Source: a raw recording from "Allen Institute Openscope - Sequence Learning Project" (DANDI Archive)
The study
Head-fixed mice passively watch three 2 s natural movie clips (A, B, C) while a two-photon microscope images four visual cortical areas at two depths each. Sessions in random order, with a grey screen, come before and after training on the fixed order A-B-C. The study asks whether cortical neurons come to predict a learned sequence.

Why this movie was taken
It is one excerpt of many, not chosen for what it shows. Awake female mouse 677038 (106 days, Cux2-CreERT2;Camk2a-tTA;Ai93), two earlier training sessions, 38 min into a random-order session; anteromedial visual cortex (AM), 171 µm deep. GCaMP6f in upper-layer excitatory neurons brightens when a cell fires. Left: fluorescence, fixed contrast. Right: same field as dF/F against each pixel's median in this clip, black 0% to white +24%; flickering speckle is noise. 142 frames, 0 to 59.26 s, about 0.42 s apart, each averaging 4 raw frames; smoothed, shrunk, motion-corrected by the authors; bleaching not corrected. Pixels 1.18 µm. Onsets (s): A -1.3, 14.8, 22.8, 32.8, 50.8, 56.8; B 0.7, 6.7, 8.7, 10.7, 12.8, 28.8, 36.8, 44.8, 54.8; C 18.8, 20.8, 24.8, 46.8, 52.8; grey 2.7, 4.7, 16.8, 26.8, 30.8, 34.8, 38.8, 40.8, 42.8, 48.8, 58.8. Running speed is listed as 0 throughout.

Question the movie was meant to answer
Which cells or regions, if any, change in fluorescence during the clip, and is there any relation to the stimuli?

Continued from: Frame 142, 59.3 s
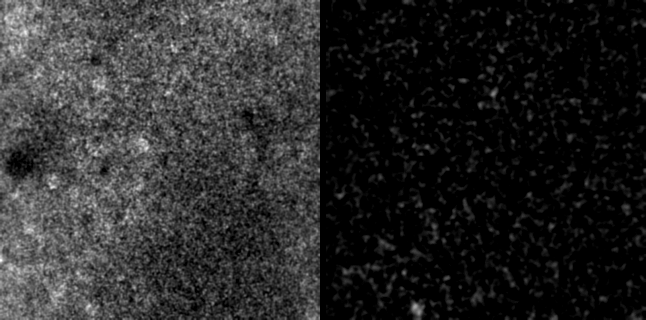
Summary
Layer 2/3 excitatory cells in AM combine visual input with feedback and local inhibition. Firing admits calcium, and GCaMP6f brightens. Over this minute most cells stayed quiet, with brief, scattered bursts in clips and grey alike: three cells at 4.6 to 5.0 s and the cell beside the small vessel-like hole at 5.5 s (grey), an upper cell at 19.8 s (C), and groups at 28.6 s (grey), 33.2 s (A), 45.4 s (B) and 51.3 to 51.7 s (A). The central soma is two touching cells: the gap-side neighbour burst in B at 13.4 to 13.9 s and from 45.4 to 46.7 s, and the larger ring burst late in C at 26.5 s. Most bursts faded within one to three frames, as calcium clearance would produce.

Two field-wide signals overlap. One rises mid-clip and falls near the end of every B; it adds the same amount to dim and bright tissue and to the indicator-free gap, so it is probably stray screen light. The other is slower, scales with resting indicator by about 5%, and tends to be higher when more cells fire, so it may be neuropil calcium, though focus could contribute.

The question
The movie answers this partly. Individual cells clearly changed fluorescence: 5.5, 19.8, 26.5, 30.7, 33.2, 45.4 to 46.7 and 49.2 s show it best. Detected bursts were about as frequent in grey as in clips, and none was reliably tied to one clip. The best candidate is the gap-side central cell, strong in two of nine Bs and weak in at least two more (9.7 and 29.4 to 29.8 s), but weak in one A (23.5 s) and silent in other Bs. Chosen from about a hundred active spots, that preference could be chance. The upper C cell was silent in all later Cs.

The whole field changed in step with all three clips, most clearly B: raised at 1.3, 9.2, 11.3, 13.4 and 55.5 s, and low at 2.5, 12.6 and 14.7 s. That relation is strong but is probably optical; the indicator-proportional part showed no consistent B response. One minute of random order cannot test sequence prediction.

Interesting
1. A clip-locked rise in dF/F need not be neural. Here the step is equal in dim tissue, bright tissue and, as far as the display allows, the gap, and a similar clip-locked course appears in another session from this mouse three days later. I am confident of the timing and fairly confident of stray light. Recording with the laser off, or subtracting the signal in the gap, would settle it.

2. Groups of about eight scattered cells fired within one frame at 28.6 s (grey), 33.2 s (A) and 45.4 s (B), with resting tissue brighter too. Shared input or a change in internal state might drive them. Confidence in the groups is good, in the cause low. Pupil size and population rate, compared with time-shuffled data, would test it.

3. Two adjacent central cells differ: one fires mostly in B, the other burst in C. They might sample different inputs despite touching, or this could be chance. Confidence is high that they are separate cells, low for tuning. Responses of each to every B and C in the full session would test it.

